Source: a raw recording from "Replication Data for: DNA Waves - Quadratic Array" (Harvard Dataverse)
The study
Cell-free polymer physics. The authors drive solutions of purified, fluorescently stained DNA by pressure through a microfluidic channel holding a square array of fixed micropillars, and film the fluorescence. DNA length (1 to about 166 kbp), concentration, buffer and pressure vary between recordings. Nothing is alive or enzymatically active.

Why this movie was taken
It is one condition of that collection: 5 kbp DNA, 422 ng/uL, in 5x TE with beta-mercaptoethanol (inferred 3%), at a nominal 200 mbar. Other recordings use the same solution at 10, 20, 100 and 2000 mbar. Widefield, 10x, field mid-array (inferred). Grey is DNA-bound dye (YOYO-1 per the paper); brightness roughly follows local DNA amount and illumination. The dark lattice is pillars, pitch about 18 µm; walls are also dark. About 1.60 µm/pixel (inferred). 225 consecutive raw frames, 21.0 ms apart, exposure 19 ms, 27.62 to 32.33 s into a 60 s recording. When pressure was switched on or off is unknown, and flow direction is not recorded. Fluid can pass several pillars between frames; single molecules are not resolved. Contrast is fixed within this movie (gamma 0.8), so brightness cannot be compared between movies. The excerpt was not chosen for its content and may be uneventful.

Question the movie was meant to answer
At this DNA length, concentration and pressure, how is fluorescence distributed between the pillars, and does it change in space or time?

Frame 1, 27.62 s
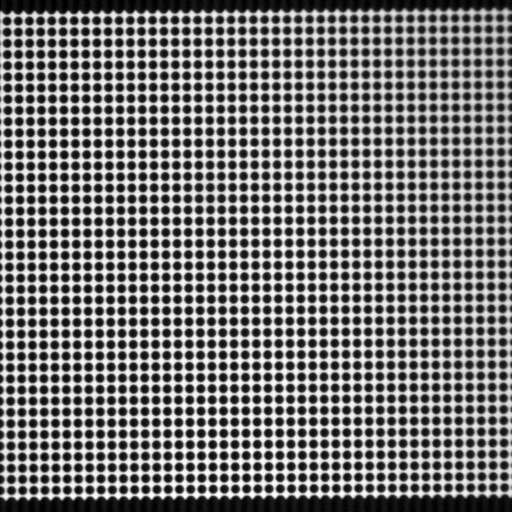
The system is a crowded solution of double-stranded DNA, pushed by pressure through the gaps of a square pillar lattice between two side walls. Each 5 kbp molecule is about 1.7 µm long if fully stretched, but at rest it should coil to a few tenths of a micrometre, far smaller than the roughly 18 µm pitch. At 422 ng/µL I estimate a few times the overlap concentration, so neighbouring coils interpenetrate but are probably only weakly entangled.

Flow past pillars shears and stretches coils, and thermal motion recoils them. In other work, long DNA that relaxes slowly stores enough elastic stress to destabilise the flow, gathering DNA into uneven zones or waves. Coils this short probably relax within milliseconds to tens of milliseconds, so the experiment asks whether 200 mbar can stretch them faster than they recover.

For now the DNA appears evenly mixed: YOYO-1 signal fills the gaps throughout the array, with no distinct bands, depleted wakes or accumulation at particular pillars. The slow dimming and softer pillar edges toward one end probably reflect illumination and focus, although a shallow concentration gradient cannot be excluded. A uniform solution looks alike moving or still, so this frame cannot show whether it is flowing.

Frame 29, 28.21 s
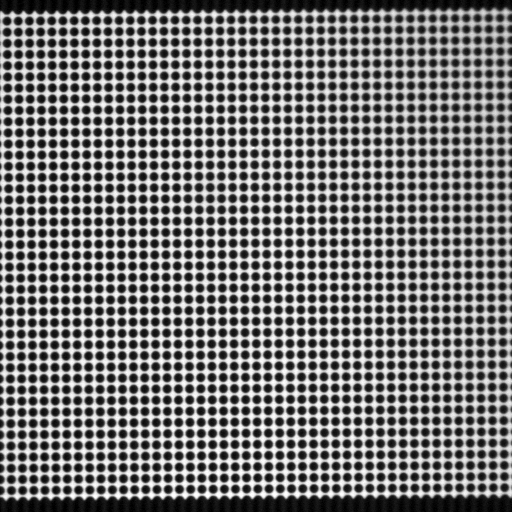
The DNA solution is flowing along the channel over these 0.6 s while staying almost perfectly mixed. A very faint texture in the YOYO-1 signal is carried along the lanes toward the brighter, more sharply focused end, and one slightly brighter patch near mid-channel drifts that way at about 1.3 mm/s. No band, wave or depleted wake forms or travels. The span probably covers tens or more relaxation times for 5 kbp coils, so a sustained elastic instability that strongly redistributed DNA had time to show itself.

Diffusion is unlikely to be hiding such a pattern. Coils this size probably diffuse at only one or two square micrometres per second, so they would wander a micrometre or two in this interval and need a minute or more to even out differences across one pitch. Because the fluid is moving, the evenness says something about these coils under flow: they probably store too little elastic stress to gather into zones. Fluctuations faster than the 19 ms exposure would blur out. The shallow dimming stays put while DNA moves through it, which favours illumination and focus, though a steady gradient remains possible.

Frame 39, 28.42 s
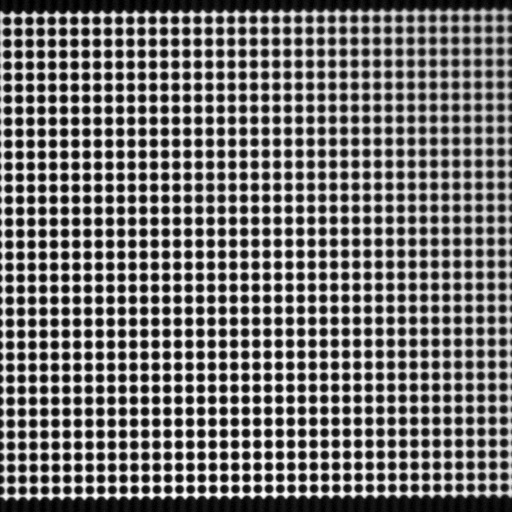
The DNA keeps flowing without visible redistribution over these 0.2 s. The faint texture in the YOYO-1 signal still moves toward the brighter end, and the fastest fluid covers about three pillar spacings per frame, near 2.7 mm/s. The signal otherwise fills the gaps evenly from wall to wall, with no brighter band, depleted lane or wake appearing even briefly.

That speed sets what motion could hide. Fluid moves roughly 50 µm during the 19 ms exposure, so a pattern only one or two pillars wide would smear out along the lanes. The waves reported for 48.5 kbp DNA in square arrays of this kind measure about 150 by 300 µm (PMC10893274), and would survive such blur as unevenness in each frame. Broad, high-contrast waves are therefore unlikely here. Coils may still stretch and recoil as they pass each pillar, because deformation that leaves the local DNA amount unchanged would barely alter this signal.

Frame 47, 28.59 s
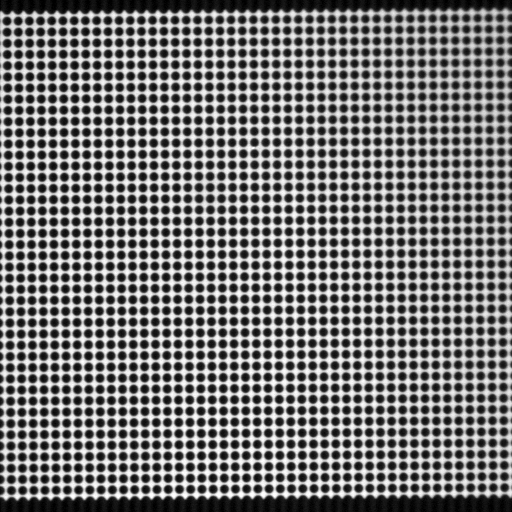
The DNA stays evenly mixed as it flows, with no visible redistribution over these 0.17 s. YOYO-1 signal keeps the same level from gap to gap while its faint texture drifts toward the brighter end, and no band or lane forms between the pillars.

The signal around single pillars adds one constraint. A steady wake or a cap of trapped DNA would stay fixed to its pillar, so motion blur during the exposure would not erase it, however fast the fluid moved. The averaged pillar profile matches to within about two percent upstream and downstream. The open junctions between four pillars look brighter than the narrow necks, but optical blur from the dark pillars probably explains that without extra DNA there. Strong, lasting accumulation at pillars is therefore unlikely despite the flow, although a weak wake a micrometre or two wide would be lost at this resolution. In other work, longer DNA at high flow builds and sheds clumps just upstream of pillars (PMC10893274); these short chains show nothing comparable here.

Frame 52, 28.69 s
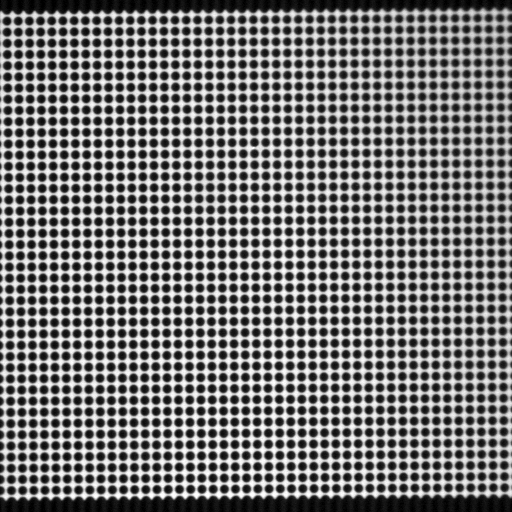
A small bright clump, probably tangled or clustered DNA or a stained particle, enters the field and is swept down one lane, while the rest of the solution stays evenly mixed. It comes in from the dimmer end, about a quarter of the channel width from one side wall, and covers roughly 1.5 pillar spacings per frame, near 1.4 mm/s. It brightens its stretch of lane by only about one percent and is drawn out along the lane by its motion during each exposure. No band, wake or wave forms around it.

The clump gives an independent tracer of flow toward the brighter end. Millimetres per second through gaps of a few micrometres imply shear rates near a thousand per second, enough to deform coils that relax in milliseconds or more.

Limited stretch is probably part of why the DNA stays even. A 5 kbp molecule has only about 17 stiff segments, so it can extend roughly fourfold beyond its coil size, against more than twentyfold for 166 kbp. Less stretch probably means less elastic stress to drive DNA into zones.

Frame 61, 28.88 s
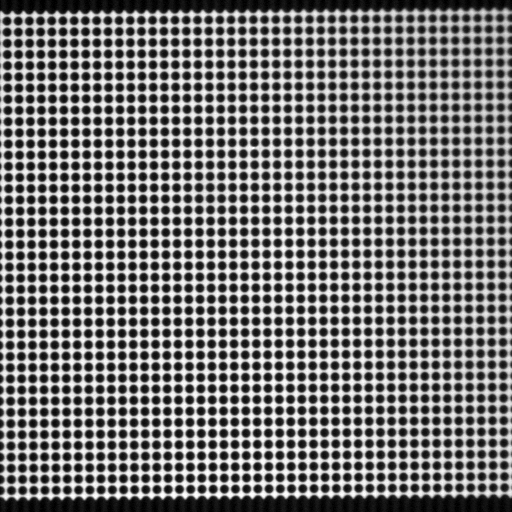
The bright clump travels on down its lane at about 1.8 mm/s, crossing nearly half the field in 0.19 s, while the surrounding DNA stays evenly mixed. YOYO-1 signal is level from gap to gap, with no band, wake or travelling wave.

The amount of fluorescing DNA also holds steady, with no visible fading since the first frame. Bleaching under steady illumination should gradually dim DNA that stays in place, but this flow replaces the DNA in the field within about a second, so bleached molecules are carried out before much loss builds up. Beta-mercaptoethanol, added in related work to suppress light-driven damage to stained DNA (PMC3799460), may help too, so the steady signal alone could not prove flow.

The gaps along the side walls are about as bright as those mid-channel, so DNA has not gathered into, or drained from, a broad zone beside either wall. In other work, flowing polymers can drift away from walls, but for coils this small the depleted layer would probably be too thin to resolve here.

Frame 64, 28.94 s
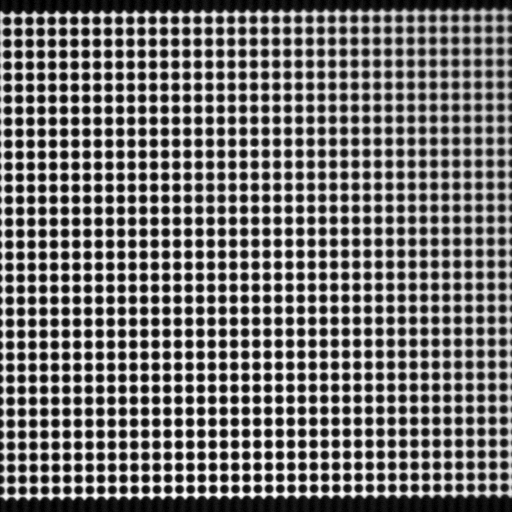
The bright clump moves on toward the brighter end over these 0.06 s, covering almost eight pillar spacings at about 2.2 mm/s, so it now runs faster than when it entered. It may have drifted into a faster streamline, nearer mid-lane or mid-height. The rest of the DNA stays level from gap to gap.

The run so far adds something. At the speed of the fastest fluid, about three pillars per frame, the DNA solution in this field of roughly 45 pillar columns would have been replaced about four times since the first frame, and about twice at the average speed. Each new batch of DNA has arrived as evenly mixed as the last, apart from rare small clumps, so neither the supply nor the array upstream is sending in visibly denser or thinner patches many pillars wide.

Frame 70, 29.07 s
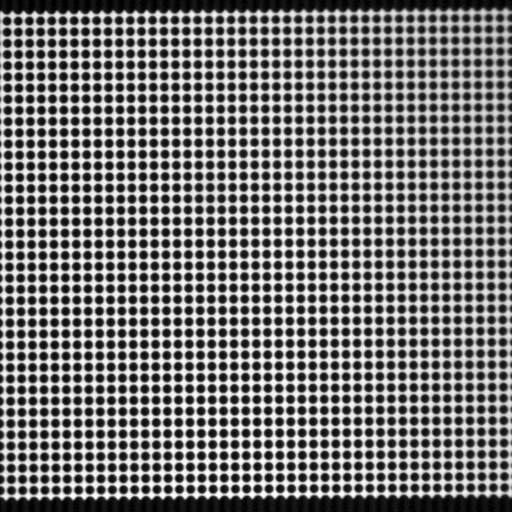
The clump leaves the field at the brighter end, having crossed all of it in about 0.44 s, and the DNA around its path stays evenly mixed. Over these 0.13 s YOYO-1 signal is level from gap to gap, and no band or wave grows in or beside the lane it used. It kept to one lane throughout, so the stream past these pillars runs straight along the array rather than switching sideways between lanes.

This evenness describes the DNA summed over the channel's depth. Widefield imaging at 10x collects light from much or all of the pillar height, so DNA shifting between the floor, mid-height and roof could leave the total in each gap almost unchanged. In other work, sheared polymers can migrate across a channel in this way. For 5 kbp coils any such shift is probably slight, but these frames cannot test it. The supported conclusion is therefore narrower: under flow, the DNA forms no strong, lasting pattern in the plane of the array.

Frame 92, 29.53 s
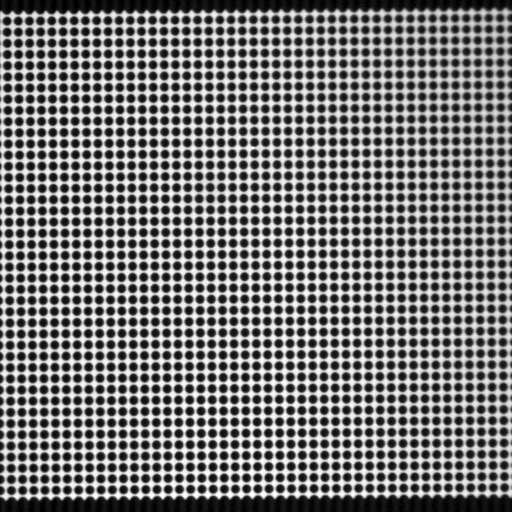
The DNA keeps flowing without visible redistribution over these 0.46 s. A second small clump crosses the field early in the interval, two lanes nearer the side wall than the first, at about 2.8 mm/s, close to the fastest fluid. Elsewhere YOYO-1 signal in the gaps stays level, and no band, lane or wake builds up around the pillars. This longer interval probably spans many relaxation times of a 5 kbp coil, so it also argues against a pattern growing slowly over a few tenths of a second.

My earlier estimate of a few times the overlap concentration needs narrowing. With coil radii of roughly 0.17 to 0.2 µm in this fairly salty buffer, which screens the charge repulsion between strands, I get about 1.5 to 3 times; measured sizes for 5.9 kbp DNA (PMC6432451) point to the upper end. Entanglement there begins near six times overlap, so each coil would share its space with only a few neighbours, too few to form a strong entangled network. That would limit elastic stress in this flow.

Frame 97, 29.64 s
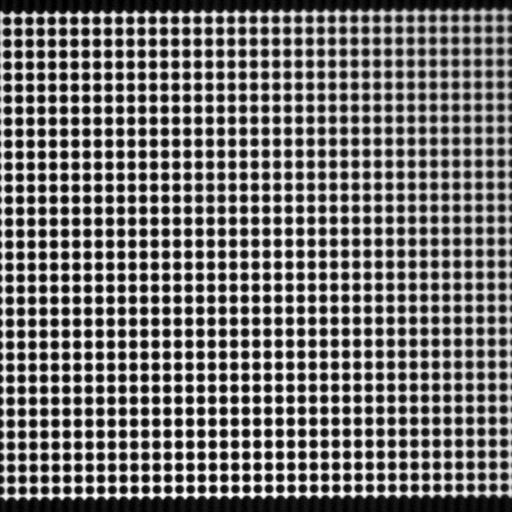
The DNA did not visibly redistribute over these 0.11 s. YOYO-1 signal stays level from gap to gap, and the slight differences between exposures do not grow into a band or wave. Five frames are too few for the faint drifting texture to show the flow by itself.

At the few millimetres per second measured earlier, viscosity should dominate: at gap scale I estimate a Reynolds number well below 0.1, so inertia alone would not make the flow unsteady. Any waves would have to come from stress in the stretched DNA, which is probably modest for coils this short.

Even DNA does not prove steady flow, however. Fluctuating streams of an evenly mixed solution carry the same amount of dye everywhere, so an instability that changed local speed or direction without concentrating DNA could go unseen in so short a span. The evidence is against strong concentration waves, not against every elastic disturbance.

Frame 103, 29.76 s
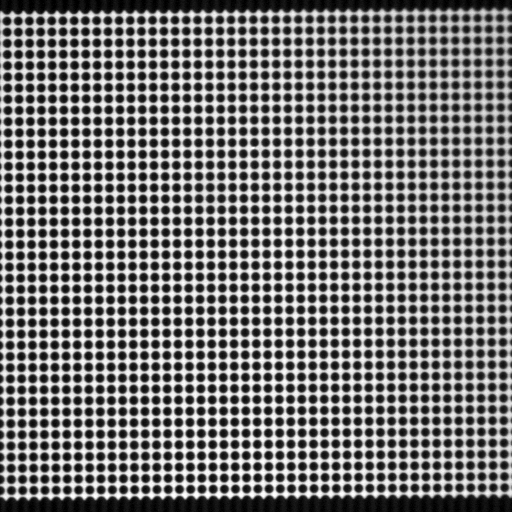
The DNA keeps flowing and stays evenly mixed over these 0.13 s. YOYO-1 signal is level from gap to gap, and its faint texture again moves along the lanes toward the brighter end.

No distinct clump passes in this interval, and the two seen earlier were isolated, each brightening its lane only slightly. Most molecules therefore remain individually dispersed: DNA backbones repel one another, and 5x TE contains no added multivalent cations that would condense them. Rare clumps could be longer DNA, a few entangled or cross-bridged chains, or stained debris; these frames cannot separate those. Smaller or fainter clumps are probably part of the drifting texture, along with molecules that carry more or less dye than their neighbours. That texture is what reveals the flow, because an ideally uniform solution would look the same moving or still.

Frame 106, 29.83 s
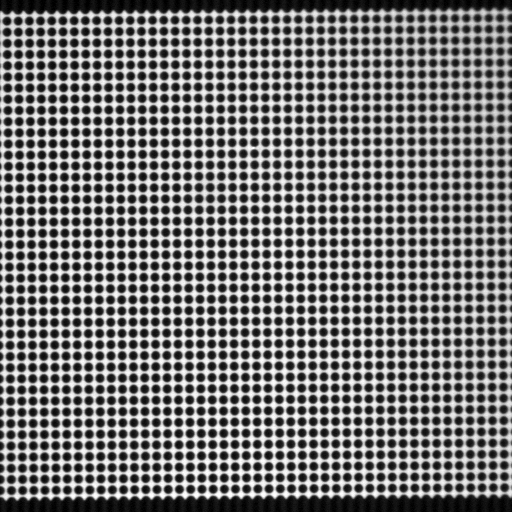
The DNA did not visibly redistribute over these 0.06 s. YOYO-1 signal stays level from gap to gap, and no lane or band persists even where the exposures differ most. The interval is too short to measure the flow again by itself.

YOYO-1 reports DNA through bound dye, and the dye does not necessarily mark every molecule equally; in other work, sparsely stained DNA carries quite unequal amounts (PMC3799460). It slides between base pairs, usually stays bound far longer than this interval, and brightens strongly on binding. Even gaps therefore mean that the stained DNA is well mixed. Unstained molecules would be unseen, but chains of the same length should move almost identically, so a hidden pattern among them is unlikely.

Bound dye also lengthens and unwinds the helix, so my 1.7 µm contour length is a minimum. Saturating dye adds roughly a third, but at one dye per 50 base pairs, as used with longer DNA in the same kind of array (PMC10893274), the gain would be only a few percent. The coils remain far smaller than a pillar gap, so the reading of short, weakly entangled DNA still holds.

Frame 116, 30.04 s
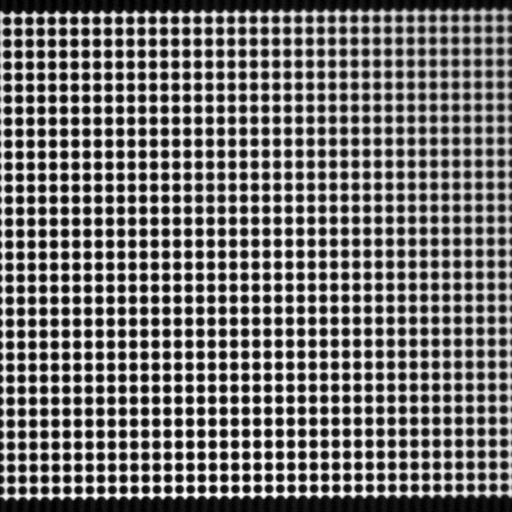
The DNA did not visibly redistribute over these 0.21 s, although it is moving. YOYO-1 signal stays level from gap to gap as its faint texture drifts toward the brighter end, and no band or lane grows between the pillars.

Gathering DNA into zones would require it to move relative to the water, and the chains themselves would resist that. Crowding coils together raises their osmotic pressure, which I estimate at a few tenths of a pascal to about one pascal here. Stress from stretched coils would have to overcome that pressure for long enough to build a dense patch. At these flow speeds the elastic stress could be of similar size, so I cannot say that osmotic resistance alone keeps the DNA even. Coils this short probably recoil too soon to sustain such a build-up, whereas in longer DNA stress lasts far longer.

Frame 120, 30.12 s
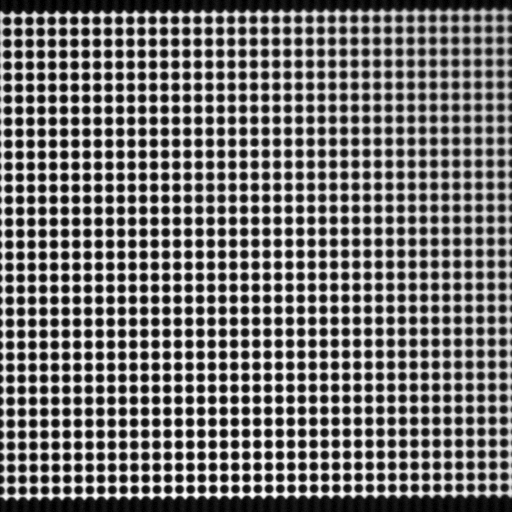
The DNA did not visibly redistribute over these 0.08 s. YOYO-1 signal stays level from gap to gap, and the small differences between exposures come and go without building into a band or lane.

At the speed of the fastest fluid, near 2.7 mm/s, the solution crosses this field in about 0.3 s, while a coil diffuses only about a micrometre. Diffusion would therefore not erase a dense or thin patch many pillars wide that formed in the array upstream, although streams splitting and rejoining around pillars could draw it out into strands too fine to resolve. In square arrays, waves of 48.5 kbp DNA need about 50 rows of pillars to develop (PMC10893274), and a field in mid-array probably lies well beyond that. The continued evenness thus argues against broad patches forming upstream as well as here.

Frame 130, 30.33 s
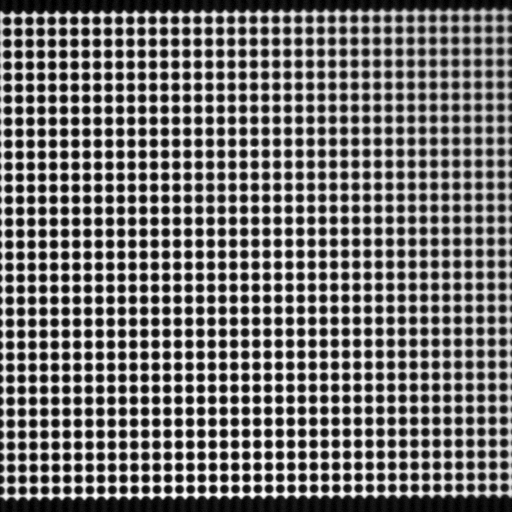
The DNA keeps flowing toward the brighter end and did not visibly redistribute over these 0.21 s. YOYO-1 signal stays level from gap to gap and wall to wall, and no band or wave travels with the faint drifting texture.

How long a stretched coil keeps its memory may matter here. Scaling down from dilute 42 kbp DNA, which relaxes in about 0.12 s (PMC6432451), I estimate about 3 ms for 5 kbp. Scaling instead from the 1.43 s used for 48.5 kbp DNA in these arrays (PMC10893274) gives nearer 30 ms. The fastest fluid reaches the next pillar after about 7 ms, and slower fluid takes longer, so whether stretch fades within one pitch or carries over a few pillars is unsettled. By the same two routes, 166 kbp DNA would remember for one to about ten seconds, across many pillars, which could help neighbouring pillars build a coordinated wave. The shorter memory of 5 kbp chains would fit the evenness here.

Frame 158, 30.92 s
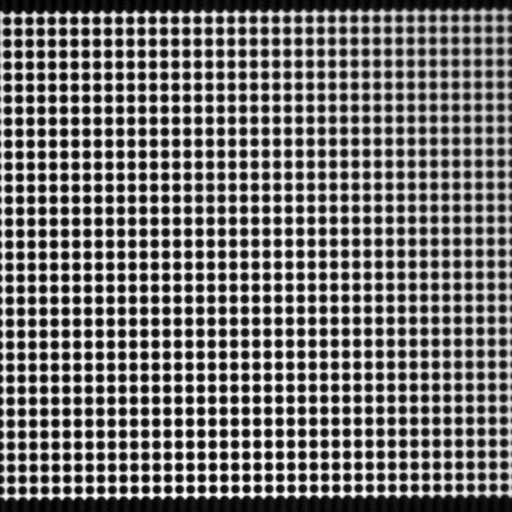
The DNA flows on without visible redistribution over these 0.59 s. Another small clump crosses the field midway through, in the same lane as the first but faster, at about 2.8 mm/s. Elsewhere YOYO-1 signal stays level from gap to gap, and nothing builds into a band, lane or wake. By my estimates a coil could relax from about twenty to two hundred times in this span, so even a pattern that took many stretch-and-recoil cycles to grow had room to appear.

The signal also shows no clear fading over the 3.3 s since the first frame, holding to within about a tenth of a percent. If the light was on from the start of the recording, DNA in still fluid would already have been exposed for about 27 s before this excerpt. Here the flow brings fresh DNA into the field within about a second, so the steady level probably reflects replacement, although slow bleaching would look the same and the level alone cannot separate them.

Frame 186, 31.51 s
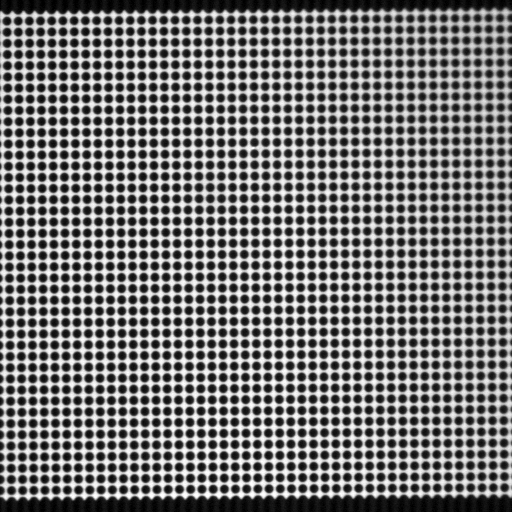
The DNA keeps flowing and did not visibly redistribute over these 0.59 s. YOYO-1 signal stays level from gap to gap while its faint texture moves toward the brighter end, and no band, lane or wake grows or moves.

At a few millimetres per second, I estimate that drag could pull on a fully extended 5 kbp molecule with at most a few tenths of a piconewton to about one. Partly coiled chains would feel less. Thermal motion resists uncoiling with only about a tenth of a piconewton, so partial stretching near the pillars is plausible. Breaking the backbone takes roughly a thousand times more than this upper limit, so the array is unlikely to be shortening the molecules. YOYO-1 binding changes noticeably only over about 6 pN (PMC4557362), so such weak tension should barely alter it and the steady signal reports where DNA is, not how stretched it is.

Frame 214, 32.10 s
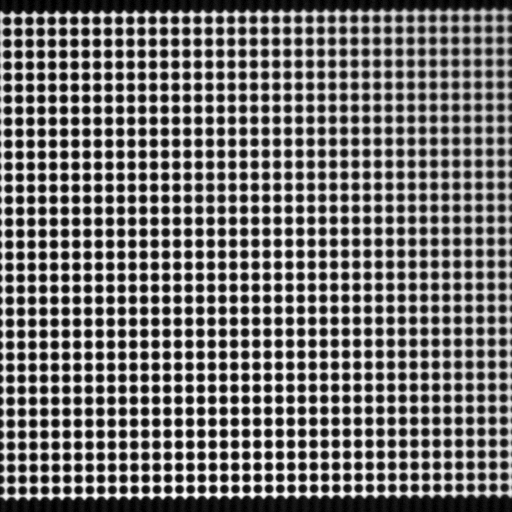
The DNA flows on and did not visibly redistribute over these 0.59 s. YOYO-1 signal stays level from gap to gap, and no band or lane travels with its faint drifting texture.

With the flow measured, two comparisons made separately so far belong together. Shear near a thousand per second acting on coils that relax in about 3 to 30 ms would deform them several to tens of times faster than they recover, so they should stretch in the gaps. The fastest fluid takes about 7 ms between pillars. If relaxation is near the short end of my range, little of the stretch carries over, and local stretching without shared memory between pillars would leave the DNA evenly spread. If it is near the long end, stretch does carry over, and the evenness would instead point to how little a short, barely entangled chain can extend.

That guess is testable: at 2000 mbar coils should meet the next pillar still stretched, so short memory could no longer be the reason if DNA stayed even there.

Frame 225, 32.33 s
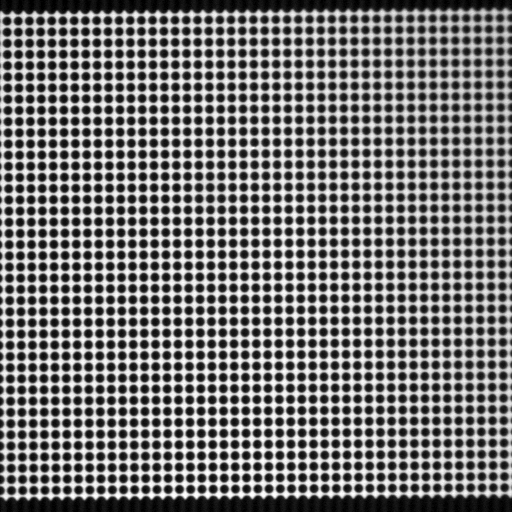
The DNA ends the excerpt still flowing and as evenly mixed as it began: over these last 0.23 s, YOYO-1 signal stays level from gap to gap as its faint texture drifts toward the brighter end, and no band, lane or wake grows or moves.

For 5 kbp DNA at this concentration and nominal pressure, these 4.7 s therefore show a uniform, steady distribution in the plane of the array under flow, apart from the fixed shallow dimming toward one end and a few small clumps carried through. At the fastest fluid's three pillars per frame, some fifteen field-lengths of fresh DNA have passed, or about half that at the average speed, without a visible broad dense or thin patch. The likeliest reason is that short, barely entangled coils store little elastic stress, and perhaps lose much of it before the next pillar. That remains a guess, because stretch is not measured here. Weak or very fine patterns, and changes slower than several seconds, also remain untested.

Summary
The system is a solution of purified, YOYO-1-stained 5 kbp DNA in a square lattice of pillars. Each molecule should coil to a few tenths of a micrometre, and at 422 ng/µL I estimate 1.5 to 3 times the overlap concentration, so coils touch but probably entangle little. The solution is flowing: a very faint texture in the signal, and a few small clumps, travel along the lanes toward the brighter, more sharply focused end, with the fastest fluid near 2.7 mm/s. Shear at that speed should stretch coils in the gaps. They reach the next pillar after about 7 ms or more, against an estimated relaxation time of 3 to 30 ms, so whether they lose their stretch in between is unsettled.

From 27.62 to 32.33 s the DNA stayed evenly mixed. YOYO-1 signal filled the gaps from wall to wall, with no band, wave, wake or depleted lane forming or travelling, and no clear fading. The clearest events were single clumps swept through, at 28.61 to 29.05 s, 29.05 to 29.32 s and 30.50 to 30.77 s. Limited stretch in short, barely entangled chains probably explains the evenness, but stretch itself is not measured.

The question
The movie largely answers this. At this length, concentration and nominal pressure, DNA is spread evenly between the pillars and does not visibly change over 4.7 s, although it is flowing. The frames at 27.62, 28.88, 29.64, 30.33 and 32.33 s show almost the same distribution. Patches about 50 µm wide vary by only about 0.1 percent, and a travelling wave of half a percent would have been plain. The only broad variation is a fixed, shallow dimming toward one end, probably illumination and focus, though a weak gradient remains possible.

Broad waves and strong, lasting accumulation at pillars are therefore unlikely here. The same solution at 10, 20 and 100 mbar shows the same one-way drift, with the fastest fluid at roughly 0.1, 0.2 and 1.2 mm/s, so speed rises about in proportion to pressure up to 200 mbar. Micrometre-scale patterns, differences over depth, fluctuations that leave DNA amount unchanged, and slower changes remain untested.

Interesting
First, one lane gap near mid-array, over a quarter of the way from one side wall, holds a small bright speck from 27.62 to 32.33 s, unmoved by the flow. It could be DNA stuck to the surface, but dust or a device defect is equally plausible; confidence is low. Imaging before DNA loading, refocusing and a DNase rinse would help separate these.

Second, the pillars show no consistent bright cap or depleted side, to within about two percent, despite the flow. DNA probably neither adsorbs strongly nor gathers in stagnant zones, with moderate confidence for large effects only. Higher magnification, followed by a DNA-free buffer wash, would test for thin layers.

Third, the clumps moved at different speeds: the one at 28.61 to 29.05 s averaged 1.9 mm/s and sped up from about 1.4 to 2.2, while the two others ran near 2.8 mm/s. Different positions across the lane and depth probably explain this; confidence is moderate for the speeds and low for what the clumps are. Sparse tracer beads with short exposures would map the streamlines, and DNase treatment of the sample would show whether the clumps are DNA.

